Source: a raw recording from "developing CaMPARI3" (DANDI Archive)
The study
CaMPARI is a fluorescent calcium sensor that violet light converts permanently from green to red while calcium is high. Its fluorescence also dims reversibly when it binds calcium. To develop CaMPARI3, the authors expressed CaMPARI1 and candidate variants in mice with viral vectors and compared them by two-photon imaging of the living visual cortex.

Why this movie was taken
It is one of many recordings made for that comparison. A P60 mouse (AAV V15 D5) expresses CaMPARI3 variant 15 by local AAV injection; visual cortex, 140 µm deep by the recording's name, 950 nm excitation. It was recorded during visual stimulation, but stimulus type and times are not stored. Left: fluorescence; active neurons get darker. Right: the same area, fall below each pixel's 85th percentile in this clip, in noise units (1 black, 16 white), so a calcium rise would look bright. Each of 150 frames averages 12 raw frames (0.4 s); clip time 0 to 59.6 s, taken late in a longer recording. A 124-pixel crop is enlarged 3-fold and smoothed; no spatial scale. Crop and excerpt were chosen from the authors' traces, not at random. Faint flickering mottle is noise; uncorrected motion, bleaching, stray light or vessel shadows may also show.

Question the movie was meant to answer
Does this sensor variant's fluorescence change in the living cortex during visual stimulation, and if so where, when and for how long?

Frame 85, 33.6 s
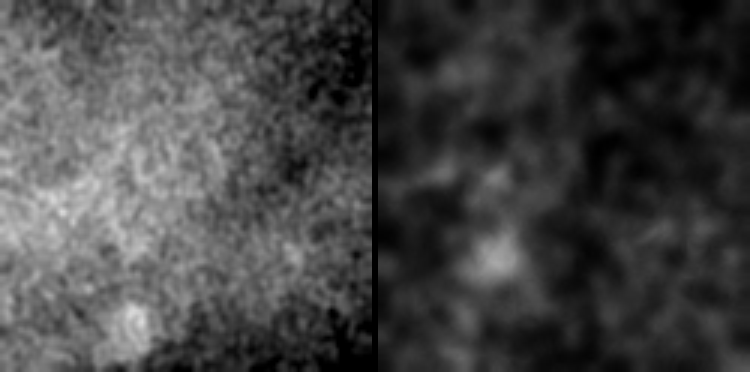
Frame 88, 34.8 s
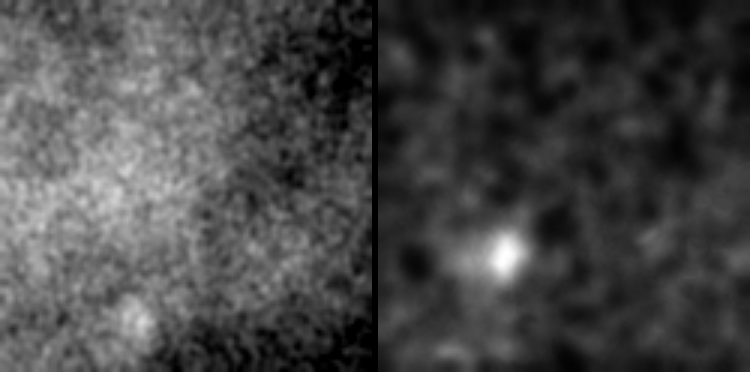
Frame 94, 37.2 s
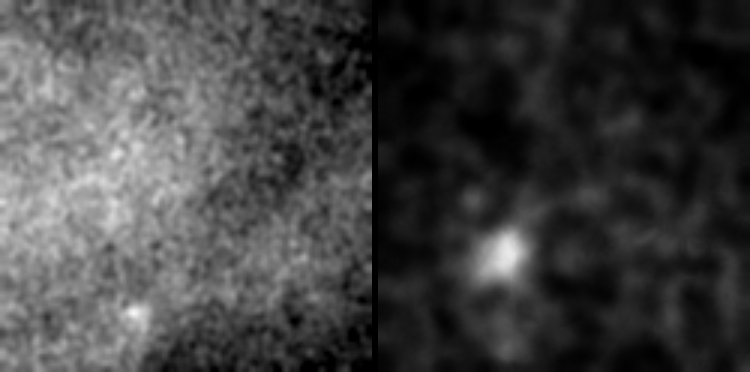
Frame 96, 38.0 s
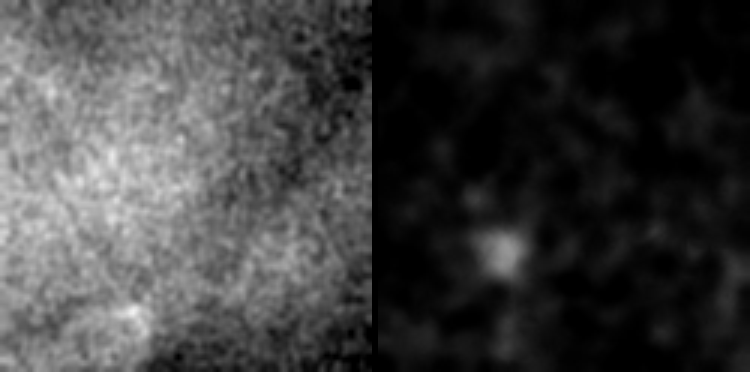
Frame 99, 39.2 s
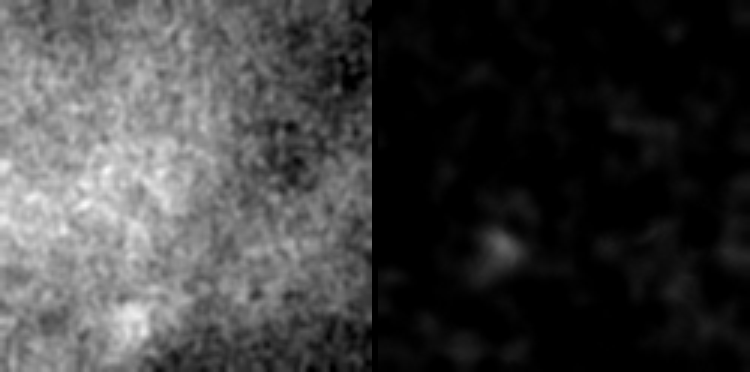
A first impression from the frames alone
One of the roughly 12 s cycles drives a far deeper and longer dip at the same site. The frames show the site dimming on every cycle. The dip from about 33 to 43 s reaches about 24% by the notes, against roughly 12 to 14% for the others, and it alone erases the site's lead over nearby tissue for several seconds. Published CaMPARI work used gratings on a 12 s cycle, so a preferred direction is a natural guess. Arousal or a few extra spikes acting on a cooperative sensor would also fit. The event at 0.0 s is cut off by the clip start and was about 13 noise units deep, so its true peak may have been larger than listed.

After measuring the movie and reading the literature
One cycle dims one spot far more
A tiny spot in mouse visual cortex dims about every 12 seconds, and in one of six cycles it dims about twice as much and for longer; the beat fits a published moving-stripe schedule, but whether a preferred stripe direction caused the deep dip could not be tested.

The tests that would decide the cause could not be run. Stimulus order, running and pupil are not stored, the clip holds only six cycles of the recording, and none is known to repeat a stimulus. What follows separates what is seen from what is guessed.

Seen: this sensor dims when calcium rises, and one compact site dims in six of six cycles, two of them cut by the clip ends. In one of the six, starting near 33 s, it loses 23.1% against 11.4-16.0%. After subtracting its surround the drop is 198 units against 87-123, with noise near 10. Across nine choices of site and ring size, the deep trial is 1.84-2.38 times the largest of three other complete trials. It lasts 6.4 s at half depth, against 2.8-4.0 s. None of 197 control positions exceeds 40 units. One measure is less favourable: regression on the surround leaves a lead of only about 1.3-fold. Masked registration and the contrast of other structures make motion unlikely, though an unmasked estimate had suggested a shift. Averaging and smoothing cannot create the dip, but the excerpt was selected for its clearest dip, so its rarity is unknown.

Inferred: the beat is probably visual. Fitted with a free period, six of six clips share a 12.0 s clock starting about 8 s into each recording (p = 0.0008), and 12 s is the published 4 s grating plus 8 s gray. One clip, 364, runs about 1 s late. The evidence is weaker with one clip per animal (p = 0.053) and not significant for the three clips starting mid-recording (p = 0.28). I put stimulus locking at about 85%, leaning partly on the published protocol.

Why one cycle was deeper is untested. A preferred stimulus is my first choice at about 55%. In one CaMPARI1 movie, 340, six of 13 sites favour one trial, spread over all three trials, with no sites at control times. In the other three CaMPARI1 movies, control times produced about as many selective sites as real trials did (7 against 5), so they give no support. The same-mouse movie 575 shows unequal responses without one clean preferred trial. The field also dims somewhat more during the deep cycle. Trial-to-trial variability, at about 30%, remains a serious rival.

The nearest paper opened, PMC9871923, already reports cells that dim to gratings, some of them direction-dependent, for CaMPARI1 and CaMPARI2. What is left is one site of CaMPARI3 variant 15 with unequal dips: real, but an ordinary kind of result. The probable 8 s plus 12k onset rule is a practical hint for testing full recordings.

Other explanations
1. Trial-to-trial variability to equal stimuli, with or without a brain-state change or cooperative sensor: about 30%. For: n=1, the excerpt was chosen for its dip, the field also dims somewhat more, control-time events occur in three CaMPARI1 movies. Against: the other five surround-subtracted drops are tight (87-123) and the deep one is 198.
2. Neuropil or blood absorption scaled at the site: about 7%. For: whole field dims each cycle and regression shrinks the lead to 1.3-fold. Against: site/ring ratio keeps 1.84-2.38.
3. Axial or lateral motion: about 4%. Against: masked registration and structural gain. Axial motion not directly measured.
4. Spontaneous coincident event or slow rhythm rather than stimulus: about 15% for the beat itself (overlaps 1). For: the per-animal clock test is borderline (0.053). Against: common 12.0 s period matching the protocol.
5. Running or pupil-linked arousal: untested, part of 1. The lab's earlier dynamic recordings used lightly anaesthetised mice, but the state of this mouse is not stored.

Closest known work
Nearest: PMC9871923 (opened in passages). CaMPARI1 and CaMPARI2 dim to 4 s drifting gratings in mouse V1 at 950 nm and 30 Hz; 'tuned' and 'oriented' cells are counted, and the Fig. 4A caption says example traces come from such cells. Same: dimming, kind of experiment, unequal depth by direction. Differs: no CaMPARI3 variant 15; directions known there.
PMC10570384 (opened): 4 s grating plus 8 s gray; CaMPARI2 read by photoconversion.
PMC6202339 (opened): CaMPARI2 fluorescence changes to 8 directions in V1, selective and broad cells.
PMC3504086 (not opened): bursts under isoflurane; only a lead.
Left as new: one site of variant 15 showing unequal dips.

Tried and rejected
- 8 s cycle, considered because 9640 frames is close to 40 x 8 s: rejected.
- Fixed-period clock test p of 1e-4: withdrawn in favour of a check.
- Single-trial CaMPARI1 sites as general proof of tuning: rejected after the control-time count; only 340 stands.
- 575 as a second view of the same site: mean images do not match by eye.
- Physical size: width 8.5-12.7 raw px after smoothing, about 5-7 um only if the ~300 um field of PMC9871923 applies.

